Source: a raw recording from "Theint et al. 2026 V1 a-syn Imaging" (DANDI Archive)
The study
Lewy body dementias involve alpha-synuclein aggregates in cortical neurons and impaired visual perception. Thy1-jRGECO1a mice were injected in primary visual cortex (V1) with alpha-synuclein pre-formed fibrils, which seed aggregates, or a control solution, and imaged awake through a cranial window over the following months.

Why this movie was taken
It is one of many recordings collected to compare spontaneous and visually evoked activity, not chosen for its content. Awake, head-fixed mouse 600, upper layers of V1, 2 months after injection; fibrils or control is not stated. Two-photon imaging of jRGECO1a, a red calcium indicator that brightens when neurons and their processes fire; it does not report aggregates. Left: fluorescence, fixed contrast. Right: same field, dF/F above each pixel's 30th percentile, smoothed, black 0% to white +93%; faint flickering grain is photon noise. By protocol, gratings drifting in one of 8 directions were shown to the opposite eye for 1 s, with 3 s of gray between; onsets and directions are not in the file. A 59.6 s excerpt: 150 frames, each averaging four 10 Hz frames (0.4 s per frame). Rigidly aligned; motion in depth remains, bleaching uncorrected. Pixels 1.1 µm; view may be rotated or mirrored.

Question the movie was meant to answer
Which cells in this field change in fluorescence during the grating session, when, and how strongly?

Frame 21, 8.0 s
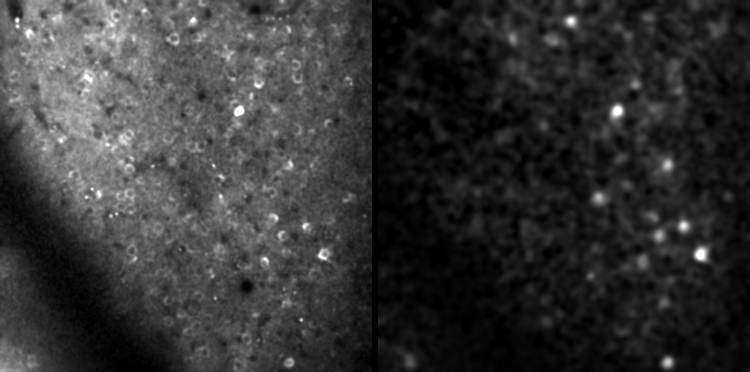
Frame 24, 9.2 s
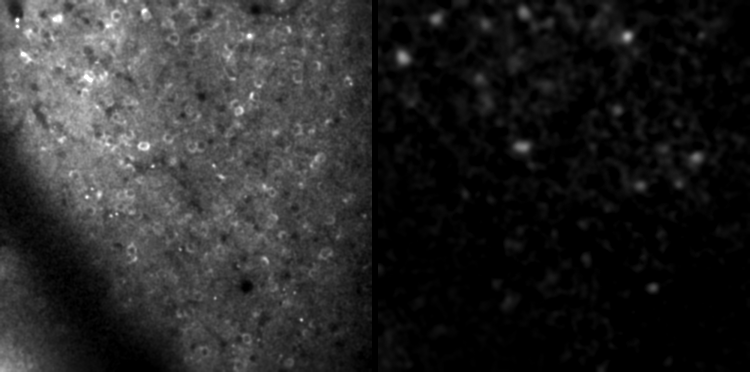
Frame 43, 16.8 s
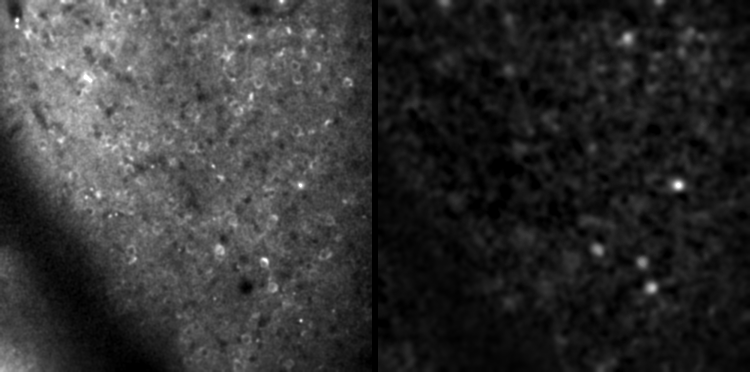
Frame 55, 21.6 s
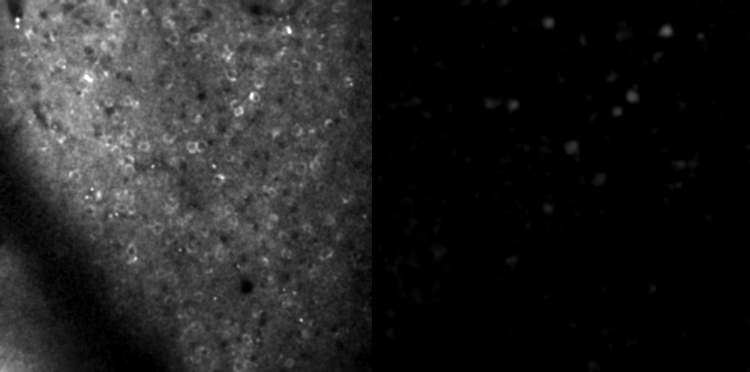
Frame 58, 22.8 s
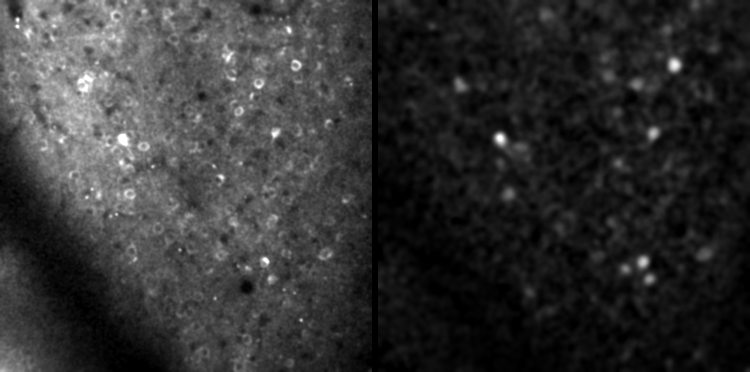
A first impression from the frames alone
The same ensemble seems to be recalled about every 16 s, or every four grating cycles. Matching cell positions across the sheets, much the same cells fire in four episodes: 6.4-8.4, 22.8-24.0, 38.8 and 54.4-56.4 s. The two neighbours are bright at 6.8, 22.8-23.6, 38.8 and 54.4-55.2 s. The upper-central neuron is strong at 8.0, 23.6 and 55.2-56.0 s. The far-side cell and its neighbour are raised at 8.0, about 24.0, 38.8 and 56.0 s. The notes treated these as turnover or as 4 s locking. If the eight directions were shown in fixed angular order, 16 s separates opposite directions of one orientation, and orientation-tuned cells would answer every fourth grating. This would make tuning partly recoverable without timestamps. Order is unknown, there are only four episodes, some cells also fire at other times, and a slow arousal rhythm could do the same. The match was made after seeing the data.

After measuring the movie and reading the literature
Two visual neurons recur every 16 seconds
Two of five named neurons in mouse visual cortex fire about every 16 seconds, as orientation-tuned cells would if drifting gratings were shown in a fixed 32-second order; two other mice show that fixed order clearly, but this recording as a whole does not.

Many visual cortex neurons answer one orientation, whichever way the grating drifts. With eight directions in fixed angular order, one every 4 s, such a cell would fire every 16 s. The first reader proposed this from stills, for five cells.

Two tests decide it: the stimulus log, which is unavailable, and a 32 s repeat, which fails in this recording. The trial 32 s away is the best match in 0 of 12 cases.

What is seen is smaller than claimed. Two of the five cells fire near 6.8, 23, 38.8 and 54.8 s, with autocorrelation of 0.5-0.6 at 16 and 32 s. An upper-central cell joins three of four episodes. The far-side cell is active in all four, but its largest responses lie elsewhere. With the chosen trial start the first three cells rank first to third of 142 sites, but rank depends on that start, and the best cell's corrected p rises to 0.069 when six cycle lengths are allowed. Across the field, 16 s cells are not in excess, 4 against 4.0 expected, and 12 s similarity equals 16 s. This is a co-active pair, not a recalled ensemble.

The fixed order is clear in other animals. In two of two further grating movies the best match lies 32 s away in 13 of 14 and 11 of 12 cases, with a second similarity peak at 16 s and 22 of 137 and 24 of 109 four-trial cells. None of three spontaneous movies shows this. A random order is thus nearly excluded in those two sessions. That the spacing reflects opposite directions, that angles advance stepwise, and that mouse 600 saw the same sequence are inferred. Shared orientation tuning remains the likeliest cause of the pair here, about 60%; chance is next.

Processing is an unlikely source. Averaging four frames gives exactly ten frames per 4 s cycle, but spontaneous movies processed identically show no 4 s comb. Cells were measured in the left panel, so the right panel's baseline plays no part. Tissue structure does follow the grating rhythm, so motion or neuropil contributes to the 4 s comb; the pair survives regression. The 59.6 s excerpt matters most: it holds under two full 32 s cycles and only four episodes.

The biology is textbook, and ordered gratings are an established protocol in awake mouse V1. The source paper could not be read, so its Methods may state the order. What remains is technical: slots can be partly recovered without a log in two mice. The absent 32 s repeat in this mouse, despite an ordinary 4 s rhythm, is a lead only; its group is unknown and a different order would explain it.

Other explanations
Chance plus post-hoc picking (about 20% for A and B): p=0.069 once all six cycle lengths are allowed, and no excess of such cells; against, four aligned episodes in two separate cells.
A different or random order in this session, with tuned cells meeting their orientation at those four times by luck (about 12%): fits 0 of 12 at 32 s; disfavoured by the order in two other mice.
Slow arousal or locomotion rhythm (about 5%): not directly testable, no behaviour record. Against: no 16 s recurrence in two spontaneous movies of this mouse.
Depth motion or unmasked neuropil locked to gratings (about 2% for A and B): tissue structure follows the 4 s rhythm in all three grating movies (0.041 here, 0.023, 0.020; about 0 in spontaneous), and the focus measure here has autocorrelation .38 at 16 s but also .37 at 12 s and .39 at 28 s. Against: transients near 100% dF/F survive regression.
Ensemble recall beyond shared tuning (about 1%): nothing separates it from co-tuning.

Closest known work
Nearest: PMC8397766 (opened): awake mouse V1, 12 grating directions shown in order, 8 repeats, 2 s on, 4 s gray; neurons respond to one or two orientations. Same: ordered cycle, sparse tuned responses. Differs: order known, GCaMP6s, no alpha-synuclein. Left as new: only the recovery of a probable order in this dataset, a technical point.
PMC6448874 (opened): eight directions, two-peaked tuning, but random order and anaesthetised two-photon.
PMC9981605 (opened): random against rotating orders in awake V1; predictability changes tuning gain.
PMC8376248 (opened): lasting visual ensembles, one direction at random intervals.
PMC8643497 (opened): cortical dysfunction after striatal alpha-synuclein seeding; returned passages describe no grating tuning.
PMC4338011 (not opened; abstract opening only): ensembles and selectivity, awake against anaesthetised.

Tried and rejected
Circular-shift null for the 4 s comb: keeps each cell's periodicity and reproduces the comb (null 95th percentile 0.163, 0.180, 0.137); so the comb does not show coordination between cells, and spontaneous movies were the control. Subtracting each cell's mean cycle biases multiples of 4 s downward. Start by lowest boundary correlation gave index 2 in the main movie; trial variance gave 6, used afterwards. Lags before high-pass filtering were dominated by slow drift.
Stray results in controls: spontaneous lags 7 trials p=0.032 in mouse 600 at 6 months and 8 trials p=0.052 in mouse 285 (0.06 after regression), and a three-trial cycle p=0.004 in mouse 600 at 6 months. Corrected over six cycle lengths, the single best cell is not significant in mouse 284 either (0.10; mouse 306 0.034), so the case there rests on population repeats and cell counts. 
Not runnable: comparison with the stimulus log; the full recording, as only 59.6 s is available.

